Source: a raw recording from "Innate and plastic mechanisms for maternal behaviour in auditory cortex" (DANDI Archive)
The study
Virgin female mice can learn to retrieve isolated pups while co-housed with a mother and litter. The authors imaged calcium in excitatory or inhibitory neurons of auditory cortex while playing pure tones, recorded pup calls and calls morphed in tempo, to ask how much of the cortex's sensitivity to pup calls is innate and how experience and oxytocin shape it.

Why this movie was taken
It is one of many recordings from several mice and stages, not chosen for what it shows. Mouse NV37 (C57BL/6), a co-housed virgin tested for retrieval every 12 h, was imaged in vivo 24 h after she first retrieved pups. Two-photon imaging of a calcium indicator (type not recorded) in excitatory neurons; a cell brightens as calcium rises with firing. Pure tones in half-octave steps were played, but sound times are not stored, so no change can be tied to a given tone. One grey panel; 232 frames, about 0.26 s apart, 59.14 s, cut from a longer recording (raw frames 300-533 of 1450). Three-frame (0.8 s) running mean, slight smoothing, fixed contrast, gamma 0.7, enlarged 1.5-fold. Motion and bleaching are not corrected, so tissue shifts or focus changes can alter brightness. Scale not recorded; orientation uncertain.

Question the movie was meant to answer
Which excitatory neurons change in brightness during a period of tone playback, when, and by how much?

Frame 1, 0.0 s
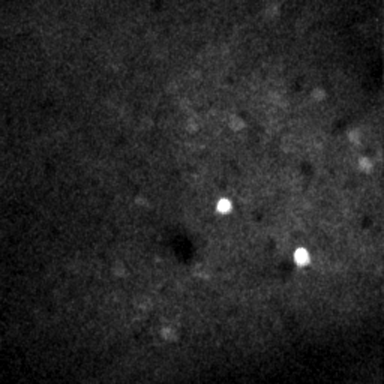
Excitatory neurons of the auditory cortex sit here in a living mouse, each soma embedded in neuropil, the mesh of dendrites and axons that gives the diffuse glow between cells. Sound reaches them through the cochlea, brainstem and thalamus, and local inhibition sharpens which tones drive each cell. When a neuron spikes, voltage-gated channels admit calcium, the indicator binds it and the soma brightens; pumps and exchangers then clear the calcium, usually over a second or so, so brief firing leaves a smeared, delayed trace. This female began retrieving pups a day earlier, and the tones test how her neurons respond to simple frequencies, against which pup-call responses can be compared.

At the start most of the population looks quiet: roughly ten somata stand only slightly above the neuropil, as expected of sparsely firing cortical cells at low resting calcium. Two compact somata are far brighter and filled throughout. They could be firing strongly, but they may equally be indicator-overloaded or unhealthy cells with calcium held high and indicator in the nucleus; one frame cannot decide, and their saturated centres would hide further rises. The large dark gap is probably a blood vessel, and the smaller ones may be vessels or unlabelled cells.

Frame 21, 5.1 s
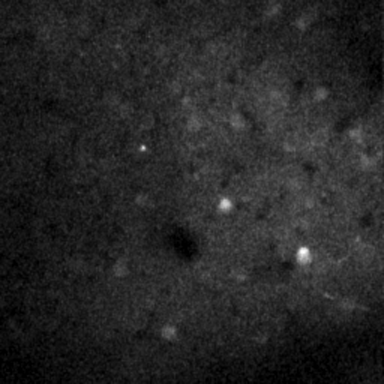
The two very bright neurons are probably clearing calcium after strong bursts. Both dim gradually from the start and lose about a third of their remaining signal between 4 and 5 s, as their centres drop largely out of saturation. This weakens the earlier idea that they are simply overloaded cells with calcium held high, although slow extrusion in a stressed cell could look similar. The tissue slides sideways by about a tenth of a soma's width near 4 s, so a small depth change may steepen that last step. A soma near the tissue's edge also fades, while the lower isolated soma holds steady, so uniform bleaching is unlikely.

Other cells become active meanwhile. A soma near the top brightens at 2.6–3.3 s, then partly fades. Beyond the lower bright cell, a thin process with a central swelling appears by 3.3 s, before the slide, is strongest near 3.6–4.1 s and dims within a second: probably a neuron just grazed by the optical plane, its soma faint and a dendrite on either side admitting calcium as it spikes. A spot much smaller than a soma brightens from about 4.1 s and stays bright to 5.1 s, perhaps a dendrite cut end-on.

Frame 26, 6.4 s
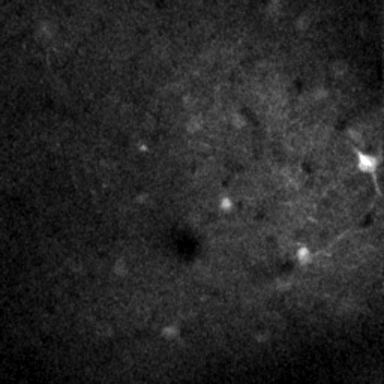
A neuron beside the tissue's edge very probably fires a strong burst, the largest rise so far. Its soma was dim until 5.6 s, brightens by 5.9 s and saturates by 6.4 s, so its true peak is hidden and the running mean blurs its onset. Its dendrites light up with it, one on either side of the soma. In other cortical neurons, spikes travel back into dendrites and open calcium channels there (PMC6664352), which would explain this joint rise.

By 6.4 s a long, thin process curves from near the edge neuron's lower dendrite toward the lower bright cell, beyond which another soma is just becoming visible. It could belong to either neuron, since both are starting to brighten, and closeness does not show a synapse.

The two earlier bright cells keep dimming, as expected if their calcium is still being cleared, and the neuron near the top fades too. The lowest soma and the faint somata elsewhere keep their brightness and the tissue barely moves, so a loss of focus is unlikely to explain either these declines or the new neuron's rise.

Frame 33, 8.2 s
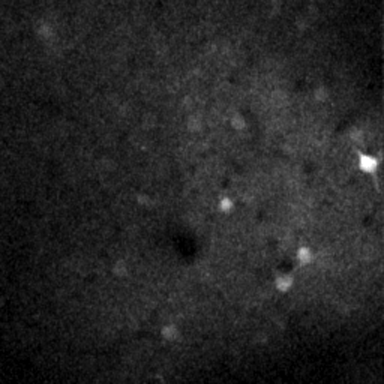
A second neuron, just beyond the lower bright cell, probably fires now. Its soma, barely visible at 6.4 s, brightens by 6.7 s, is clear by 6.9 s and is strongest near 7.9 s. The long process brightens with it, is strongest near 6.7–6.9 s, and runs past the lower bright cell to reach this soma, so it is most likely this neuron's dendrite, with its far end passing close to the edge neuron's lower branch.

The edge neuron's soma stays saturated while its lower dendrite loses more than half its signal by 8.2 s, and the long process has nearly gone. Thin dendrites have more membrane per volume, so their pumps can clear calcium sooner than a soma can.

A far upper neuron probably fires as well: its blurred soma and fine processes brighten from about 6.1 s, are strongest near 7.4 s and then fade, as the small spot does. The lowest soma and the other faint cells hold steady through these seconds, so these are better read as separate calcium transients than as tissue leaving focus. The two original bright cells dim only a little further.

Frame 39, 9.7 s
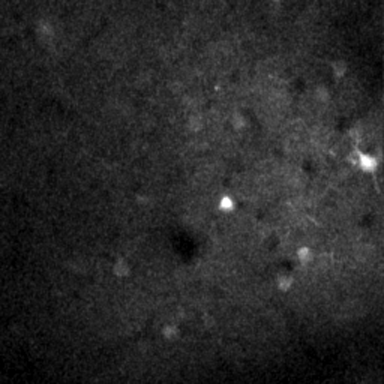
The upper of the two original bright neurons, the compact cell just above the presumed vessel, is probably firing again. Its soma starts to brighten by about 8.4 s, climbs steadily and is saturated at its centre by 9.5 s. This ramp suggests repeated spikes adding calcium faster than pumps remove it, though the running mean stretches it. Its lower bright partner dims slightly instead and quiet somata hold steady, so a return of focus cannot explain the rise. A fall and then a rise also argue against calcium fixed high by damage.

The second neuron fades gradually, consistent with calcium clearance after its burst. The edge neuron's soma stays partly saturated, so its decay is hard to follow.

From about 9.5 s the wider network joins in. The neuropil across the whole field brightens by about 10% by 9.7 s, fine processes appear within it, the edge neuron's upper dendrites show more branches while its lower one returns, a bright spot appears among the upper somata and a faint soma emerges above the edge neuron. Neuropil glow sums the activity of many local axons and dendrites, so this looks like the start of shared drive, from a sound or spontaneous network activity.

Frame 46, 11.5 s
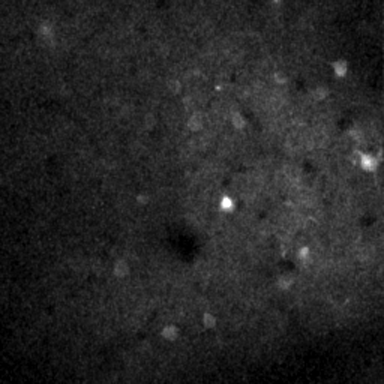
A surge of activity sweeps the whole field, and several neurons fire within it. The neuropil peaks near 10.2 s, about 20% above its usual level in every part of the view, and is back to baseline by 11.8 s, while fine processes light up and fade with it. Synchronous calcium entry in many axons and dendrites would do this; the quiet lowest soma does not brighten and the tissue does not slide, so a focus or gain change is unlikely.

Beside the lower isolated soma, a cell barely visible at 9.7 s is distinct by 10.0 s with a short process, peaks near 10.5 s and has halved by 11.3 s. That quick rise and slower fall fit a brief burst whose calcium is then removed. Its rim is brighter than its centre at first, suggesting indicator kept out of the nucleus, as in healthy cells. A soma above the edge neuron instead ramps up to about 11.3 s and stays raised, perhaps from repeated spikes, and a fainter ring nearby rises with it.

The edge neuron pauses in its decline near 10.0 s as its dendrites peak again, so it probably spiked once more; then soma and dendrites fade. The second neuron also keeps fading, while the compact neuron remains saturated.

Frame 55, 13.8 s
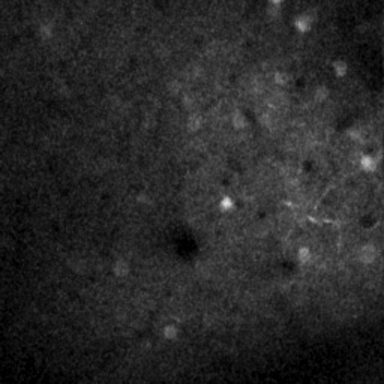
The active set is turning over as a second, smaller surge spreads through the field. A neuron near the top, the one that brightened briefly at 2.6–3.3 s, fires again more strongly: its soma appears by 12.8 s, is bright by 13.1 s and peaks near 13.6 s, as expected if calcium enters quickly during spikes and leaves more slowly. The compact neuron falls steadily out of saturation, and the soma above the edge neuron dims; both probably clear calcium as firing slows.

The neuropil, slightly below its usual level at 12.3–12.8 s, is about 10% above it by 13.8 s, again across the whole field. Between the edge neuron and the lower bright cell, a thin process emerges by 12.8 s and is bright at 13.8 s, broken into segments with fainter branches. Dendritic calcium entry probably explains it, from a cell whose soma lies out of plane; the edge neuron is a less likely source, because its soma is dimming and its own dendrites have faded. A broad faint soma near the edge rises at the same time.

The second neuron, the cell beside the lower isolated soma and the upper spot fade smoothly toward the neuropil, the time course expected of calcium clearance, while the lowest soma stays constant.

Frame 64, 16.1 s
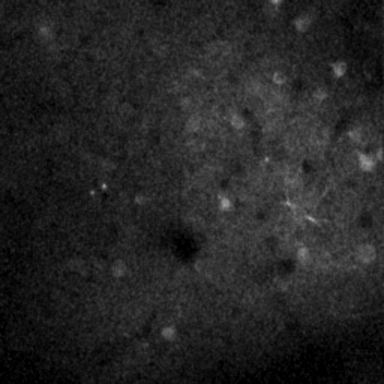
The neuron near the top is probably clearing calcium after its burst: its soma fades to half by about 15.4 s, a decline consistent with extrusion. The compact soma just above the presumed vessel also dims.

The broken process stays bright along its central segments while its side branches change. One fades by 14.8 s, then strengthens at 15.4 s as a second branch, faint at 14.8 s, becomes clear; both weaken by 16.1 s. The central segments are strongest at the same moment, and the neuropil rises slightly too, more in this upper side of the field. A second calcium rise running through one dendritic tree explains this best.

The soma above the edge neuron brightens modestly twice more, near 14.3 and 15.6 s, and a ring-shaped soma beside it keeps rising and falling in step, its dark centre a nucleus that excludes indicator. A quieter soma lying between them does not follow, so these look like repeated firing under shared input and not a change of plane.

On the opposite side of the field, two tiny spots emerge from about 15.4 s and brighten together by 15.9 s; a third appears among the somata. They may be dendrites cut end-on or active boutons.

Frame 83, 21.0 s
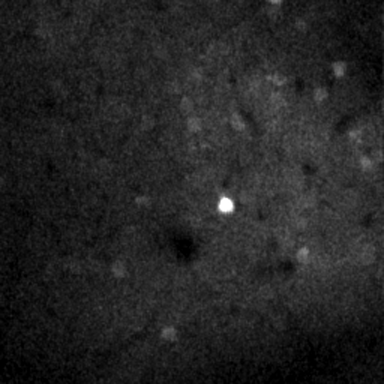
The compact neuron just above the presumed vessel very probably fires a strong, sustained burst, reversing the decline I noted at 16.1 s. Its soma stays modest until 18.9 s, is saturated at its centre by 19.5 s and remains so at 21.0 s. Calcium is therefore entering at least as fast as it is removed, or has climbed so far that clearance is still hidden above saturation. Most neighbouring somata and dark gaps stay in place without a comparable rise, so focus drift is an unlikely cause. A faint, thin line slanting away from the soma appears at 19.7–20.2 s, just after the rise, and may be its dendrite invaded by the same spikes.

The compact cell is not alone. The soma above the edge neuron brightens in two steps near 18.2 and 19.7 s and its ring-shaped neighbour rises with it, while the neuropil climbs only slightly. Repeated spikes in a few cells fit this better than a field-wide surge.

The edge neuron fades slowly, probably still clearing calcium, and the neuron near the top declines too. The branched process and the paired spots weaken sharply by 16.9 s and are gone by 18.4 s, as expected if thin processes clear calcium quickly.

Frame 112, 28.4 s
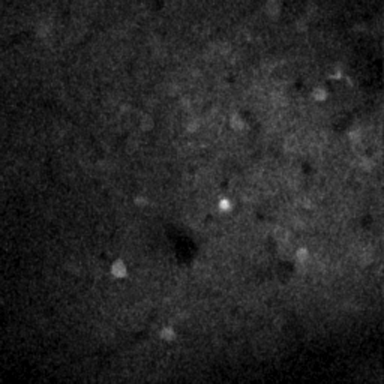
The compact neuron above the presumed vessel is now probably clearing the calcium from its burst, while a different neuron fires. Its saturated core shrinks from about 22 s and is nearly gone by 26 s, and the soma is clearly dimmer by 27.1 s, with little further fall by 28.4 s. A decline over several seconds is slow for simple extrusion after brief firing, so a large calcium load or some continued spiking probably prolongs it.

On the other side of that vessel, a soma faint at 22.3 s brightens by 23.6 s, is brightest near 24.3 s and then fades slowly. Its rim outshines its centre at the peak, suggesting a healthy cell that keeps indicator out of its nucleus. The lower isolated soma barely changes, favouring a real calcium rise over a focus shift. The neuron near the top rises weakly again at 23–23.8 s, its third and smallest event, and a soma toward the upper side edge roughly doubles in brightness at 27.4–27.9 s, then starts to decline.

Near the upper tissue edge, the soma above the edge neuron has faded into the neuropil, and a fine branched process lights up in its place by 28.4 s. That is probably dendritic calcium entry, although a small depth change there cannot be excluded.

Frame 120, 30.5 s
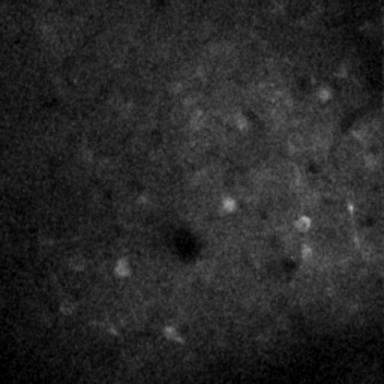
A neuron on the far side of the compact cell from the vessel very probably begins firing at the end of this interval. Its soma is barely distinguishable at 30.2 s and stands out as a bright ring by 30.5 s. Such an abrupt rise fits calcium entering through spike-opened channels, and the dark centre suggests a nucleus that excludes the indicator.

A thin process farther toward the tissue's side edge leads it, faint at 29.7 s, clear by 30.2 s and brightest, with a small swelling, at 30.5 s. It may be a dendrite of another cell admitting calcium; no link to the ring-shaped soma is visible.

The tissue also moves: between 29.7 and 30.2 s the vessel gap rounds and several somata soften together, so focus may have helped reveal the process and a short extension from the lowest soma. The ring appears mostly after that step, which favours real calcium entry. The compact neuron dims further, probably from continued clearance plus this shift, and the branched process near the upper edge fades.

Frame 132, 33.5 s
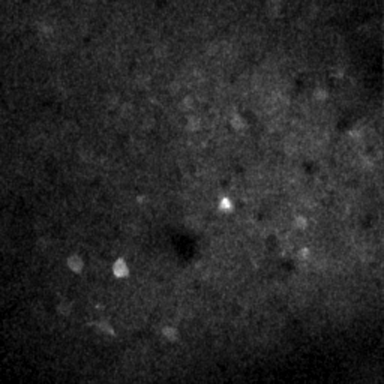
Many excitatory neurons probably fire almost together, a change from the mostly isolated bursts just before. By 31.0 s the ring-shaped neuron peaks, and a soma beside the one across the vessel from the compact neuron lights up with a proximal dendrite. A second, smaller ring-shaped soma below it, an elongated cell near the lowest soma and a soma farther up that side brighten too. The neuropil rises about 13% at the same moment across the whole field, as in the surge near 10 s. Shared input, from a sound or spontaneous network activity, could recruit them. The tissue stays displaced sideways by about a tenth of a soma's width until 33 s, so the animal may have moved, but the lowest soma, compact neuron and vessel gap change little, so focus alone is unlikely. The ring-shaped cells halve within a second, fitting brief spiking followed by calcium clearance; the cell beside the soma across the vessel and the elongated cell stay raised to 33.5 s.

The soma across the vessel follows slightly later: it brightens by 31.5 s with a short dendrite, is strongest near 31.7 s and declines slowly. Further spikes may sustain its calcium, while its thin dendrite clears sooner.

The compact neuron then fires again, still dim at 33.0 s but starting to saturate at its centre by 33.5 s. Its rapid recovery from decline again favours real spiking over damage or drift.

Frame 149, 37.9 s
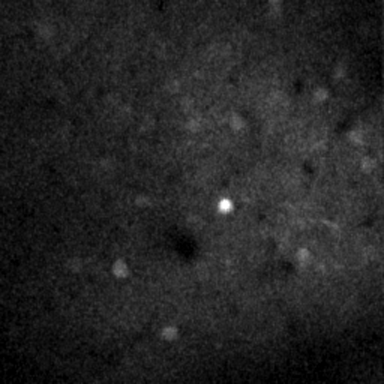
The compact neuron continues the burst that began near 33.5 s. Its saturated core widens by 34.3 s and stays broad to 35.6 s, then loses more than half its area by 37.9 s, so calcium entered quickly and is now being cleared. The faint, thin line slanting away from the soma reappears at 33.8–34.3 s, where it showed during the 19 s burst. Its return with the soma makes it probably this cell's dendrite.

The two somata across the vessel fade over the same seconds, one almost into the neuropil, while the lowest soma holds fairly steady. That favours calcium clearance after their earlier firing over a general loss of focus. The elongated cell near the lowest soma fades further and is barely visible by 35.1 s.

Near the upper tissue edge, the branched process brightens sharply at 33.8–34.6 s and dims by 35.8 s. Such a brief rise in the same area as before, with the neuropil about 5% up, makes dendritic calcium entry more plausible than a depth shift. A second small neuropil rise follows at 36.1–36.4 s, when a fine process ending in a bright spot appears below the compact neuron; by 37.9 s a thin process toward the side edge is visible too. Neither can be assigned to a cell.

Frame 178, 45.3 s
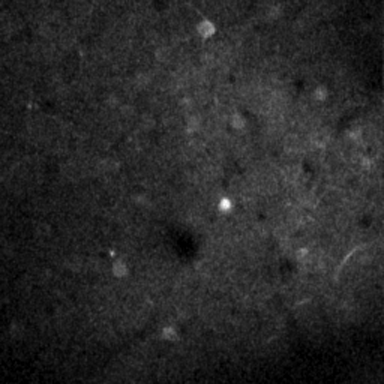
The compact neuron probably fires again before its earlier calcium has cleared, its fourth such rise. Its core has almost left saturation by 39.2 s, is broadly saturated again by 40.5 s, peaks near 41 s, then shrinks steadily and is almost clear of saturation by 45.3 s. That slow decline suggests a large calcium load being extruded, perhaps with some continued spiking. Its slanting dendrite-like line shows again at 40.2–40.7 s. The vessel gap looks alike at 39.2 and 44.0 s although the neuron is dim at one and saturated at the other, so focus does not explain its changes.

Near the lower tissue edge, the process with a central swelling that lit up near 4 s brightens again by 40 s, fades by 42.8 s and is gone by 44.0 s, consistent with renewed calcium entry in that cell. The soma toward the upper side edge also rises weakly, peaking near 41.2 s.

By 45.3 s a soma near the top, indistinct at 44.3 s, is bright with a thin process leaving it, so that neuron has just fired. The neuropil surges with it, about 11% above its usual level and most strongly in that part of the field, and a curved process near the side edge and a small spot beside the soma across the vessel appear too. Shared input could recruit them together. The tissue slips sideways slightly at 44.3 s, about a second earlier, so the animal may have moved first.

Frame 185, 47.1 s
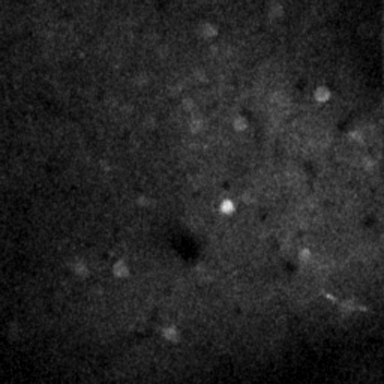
A soma toward the upper side edge probably starts firing at the end of this interval. It is unchanged at 46.9 s and clearly brighter by 47.1 s while its neighbours are not, as expected if spikes are adding calcium. The neuron near the top peaks near 45.6 s and falls to half by about 46.8 s, its thin process disappearing first. Clearance after a brief burst would fit, with the finer branch emptying sooner.

The surge is ending: the neuropil falls from about 10% above its usual level at 45.6 s to slightly below it by 47.1 s. The curved process near the side edge peaks around 45.6–45.8 s and is almost gone by 46.9 s, and the small spot across the vessel vanishes. In their place, the process with a central swelling near the lower edge brightens from 46.6 s, and a second soma across the vessel, the one active near 31 s, rises weakly. Activity has therefore moved to other cells. The tissue slides slightly at 47 s, but the lowest soma and the vessel gap are unchanged, so a depth change explains little of this.

The compact neuron dims only slightly, so its calcium load is still clearing slowly.

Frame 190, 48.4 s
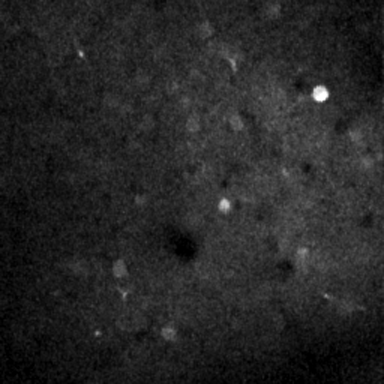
The neuron toward the upper side edge very probably fires a strong burst, confirming the onset at 47.1 s. Its soma climbs through every frame, begins to saturate by 47.9 s and has a broad saturated centre by 48.4 s, when the climb levels off; calcium entry has outpaced extrusion and the true peak is hidden. The running mean stretches this one-second climb. Most other somata hold or dim over the same second, so a return of focus cannot easily explain it.

The compact neuron keeps clearing calcium, with little saturation left. The second soma across the vessel and the neuron near the top fade too, as does the segmented process.

From 47.9 to 48.4 s, separate fine processes appear: one near the top, a forked one below the remaining soma across the vessel, and small spots elsewhere. The neuropil rises with them, from about 5% below its usual level to slightly above it, which suggests modest shared input to many dendrites and axons. The far upper spot lies where a spot also lit in the first 3 s, so it is probably one structure that admits calcium repeatedly.

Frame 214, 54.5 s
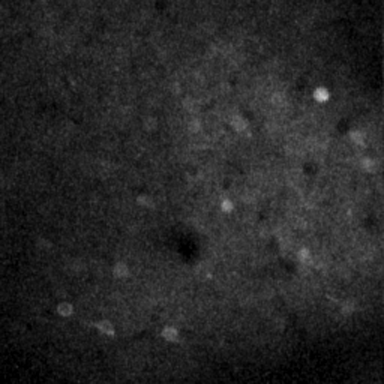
Two excitatory neurons across the presumed vessel, toward the lower tissue edge, probably fire together at the end of this interval. Neither soma is distinguishable at 53.5 s, but by 54.5 s one is a clear ring and its neighbour has a bright end and a process leading away. Both occupy the places where a small ring and an elongated cell lit up together at 31 s, so the same pair has been recruited again. Their darker centres suggest nuclei that exclude indicator, as in healthy cells. The neuropil rises about 5% with them, the lowest soma and the soma across the vessel change little, and shared input is therefore more likely than a depth shift.

The neuron toward the upper side edge is probably clearing its burst: still partly saturated at 49.4 s, it drops by 50.4 s, then declines slowly and levels off by 53.5–54.5 s, still bright. Residual calcium or continued low-rate spiking could hold it there. The compact neuron also dims, mostly before 51.5 s.

The fine processes near the top and below the soma across the vessel fade sooner. A process and spots near the lowest soma and vessel, clear near 52 s, have largely gone by 53.5 s. Near the lower edge, the process with a central swelling brightens again from 52.7 s, and by 54.0 s the swelling itself is visible, as expected of a soma.

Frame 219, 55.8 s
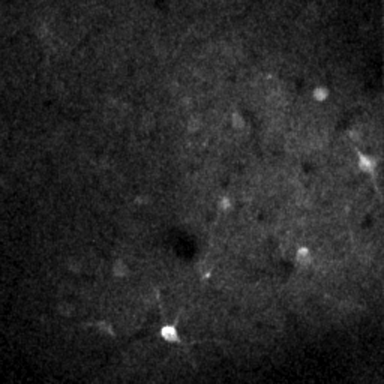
The lowest neuron, quiet for the whole recording until now, very probably fires a strong burst. Its soma starts to brighten by 54.8 s, reaches saturation by 55.6 s and stays there. A process at its base shows by 55.0 s, and two dendrites on the opposite side are clear by 55.6 s, so calcium probably enters throughout the cell as spikes travel back into its branches.

Two earlier cells follow roughly half a second later. The edge neuron, silent since its burst near 6 s, fires again: its soma and a dendrite on either side rise from 55.3 to 55.8 s. The lower of the two originally bright neurons brightens over the same half second, mainly at one pole of its soma, its first clear rise since it faded. Shared drive with different delays could recruit all three, or they may fire independently. The compact neuron and the one toward the upper side edge do not brighten, so focus alone is unlikely. The spot beside the vessel also brightens by 55.8 s.

The small ring-shaped soma across the vessel has halved by 55.3 s. It fell as fast after firing at 31 s, so this is probably its usual brief response; its elongated partner lasts longer, as it did then.

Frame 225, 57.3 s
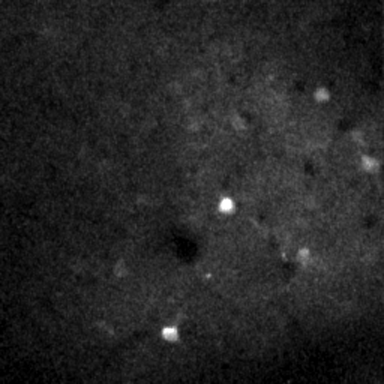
The compact neuron above the presumed vessel very probably fires again, its fifth rise in this recording. Its soma stays dim until 56.6 s, starts to brighten by 56.8 s and is saturated through its centre by 57.3 s, so calcium is entering far faster than it is removed. Its neighbours dim or hold over the same half second, which makes focus an unlikely cause. These repeated, irregularly spaced recoveries show that the cell can lower its calcium and load again, arguing further against damage.

The previous group is clearing meanwhile. The edge neuron and the lower of the originally bright neurons both peak near 56.1 s, then fade, and the edge neuron's dendrites are almost lost by 57.1 s. The lowest neuron keeps a bright soma, but its saturated area shrinks and its dendrites fade from about 56.6 s. Thin branches probably empty sooner than somata. The neuropil, about 7% up at 56.3 s, falls back with them.

A faint, thin line between the compact neuron and the lower originally bright cell emerges by 57.3 s, on the track where it appeared with the bursts near 19, 34 and 40 s. A line that returns with this soma is probably its dendrite, although the link to the soma is still not visible.

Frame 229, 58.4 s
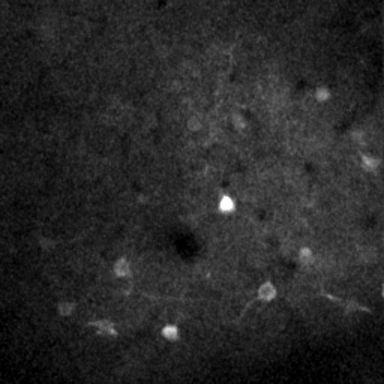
Several excitatory neurons near the lower tissue edge probably fire almost together, a joint event resembling the one at 31 s. A ring-shaped soma, not distinguishable at 57.9 s, appears by 58.1 s and is bright by 58.4 s with a process leading away. Over the same half second, the cell toward the side edge, a faint central swelling with a dendrite on either side, lights up again. Across the vessel one soma brightens, and so does the pair seen together at 31 and 54.5 s. The neuropil rises about 8%. Shared input, from a sound or spontaneous network activity, could recruit them; the running mean hides any short delays.

The compact neuron's saturated core widens by 57.6 s and stays broad, while the lowest neuron loses its saturation, probably clearing calcium. The vessel gap changes little, favouring real calcium entry in the group. A faint upper ring and fine processes near the top also emerge by 58.4 s, as expected if dendrites elsewhere join the surge. The tissue slips sideways slightly at 57.6 s, just before the event, so a movement of the animal may precede it, and a small depth change may add to the finest detail. The long, thin process below the soma across the vessel cannot be assigned to a cell.

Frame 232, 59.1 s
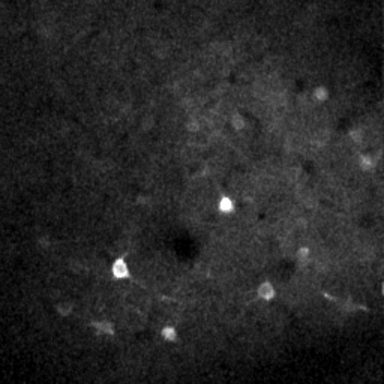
The soma across the presumed vessel very probably fires a strong burst as the recording ends. Already rising at 58.4 s, it brightens sharply by 58.9 s, and its rim is largely saturated by 59.1 s around a darker centre, as expected if calcium-bound indicator fills the cytoplasm and is mostly kept out of the nucleus. A short process at its tip and a thin one from its base become visible too, probably dendrites invaded by the same spikes. The basal one points toward a remaining segment of the long process I could not assign at 58.4 s, so that may be this neuron's branch, though a gap separates them.

The rest of the joint group peaks slightly earlier. The ring-shaped soma climbs by almost half again to 58.9 s and only then starts to dim, the pair is strongest near 58.6 s and is fading by 59.1 s, and the lowest neuron keeps fading, consistent with brief firing and clearance. The compact neuron stays saturated. The neuropil falls from about 8% above its usual level to 2%, and the fine processes near the top vanish with it, as expected when a surge of dendritic calcium clears; the one cell's steep climb runs against this decline.

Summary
Sound reaches auditory cortex through the cochlea, brainstem and thalamus. When excitatory neurons there spike, calcium enters, the indicator brightens, and pumps and exchangers then restore low calcium. Here strong bursts in a few neurons rode on brief surges of activity across the neuropil, while many somata changed little. Sparse strong firing is typical of awake auditory cortex: in rats, sounds strongly drive under 5% of neurons at any instant (PMC2214813).

Two bright neurons dimmed over the first 5 s. The edge neuron and others rose at 6–8 s. The largest surge, near 10.2 s, lifted the neuropil about 20%; smaller ones followed near 13.8, 31, 45.3, 56.3 and 58.4 s. The compact neuron above the presumed vessel rose five times, and its recoveries argue against damage. Six or more cells brightened together at 31 s; the upper side-edge neuron burst at 47–48 s.

Activity then concentrated toward the lower tissue edge: the lowest neuron at 55 s, with the edge neuron and the lower originally bright cell firing again just after, a group at 58.4 s, and the soma across the vessel at 59 s. Most decays were slower than rises, as expected for calcium clearance. Quiet somata and background texture stayed the same throughout, so drift out of focus explains little, apart from brief sideways slips.

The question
Partly answered. The movie identifies the clearest changing neurons and times their rises to about a second, given the running mean: edge neuron (5.9–6.4 and 55.3–56.1 s), compact neuron (8.4–9.5, 18.9–19.5, 33.0–33.8, 39.4–40.5, 56.6–57.3 s), soma across the vessel (23.6–24.3, 31.2–31.7, 58.4–59.1 s), upper side-edge neuron (47.1–48.4 s) and lowest neuron (54.8–55.6 s).

"How much" is answered only by rank for the strongest cells, whose saturated peaks are lost, and gamma distorts the displayed differences. Neuropil changes stay unsaturated, at roughly 5–20%. Brightness cannot be converted to spike number here, and without sound times none of these can be called a tone response.

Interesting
1. The compact neuron bursts five times, whereas its initially bright partner rises only once more, modestly, at 55.8 s. They may differ in tuning, excitability or adaptation. I am sure of the contrast but not of the cause. Test: align motion-corrected traces to tones across the full recording, with silent trials.

2. A ring-shaped neuron and its elongated neighbour across the vessel light up together three times, at 31, 54.5 and 58.4 s, each time with a rise in neuropil. This could be a recurrent ensemble or shared drive. Confidence in the joint activity is good, in the cause low. Slight sideways slips precede the 31, 45 and 58 s surges by about a second, but not the largest at 10 s. In other mice, small whole-body twitches occur spontaneously or after tones and are represented in auditory cortex (PMC13326863). Test: record tones and face and body movement together, compare correlations in sound and silence, then stimulate one member optically.

3. The process with a central swelling near the lower edge lights up near 4, 40, 47, 53 and 58.6 s. The swelling is probably a soma grazed by the optical plane, with a dendrite on either side; at 48.4 s one branch outshines it. Either the soma lies mostly out of plane or the dendrite admits calcium locally. Confidence is low. Test: fast volumetric imaging of soma and dendrites with a calcium-independent structural marker.

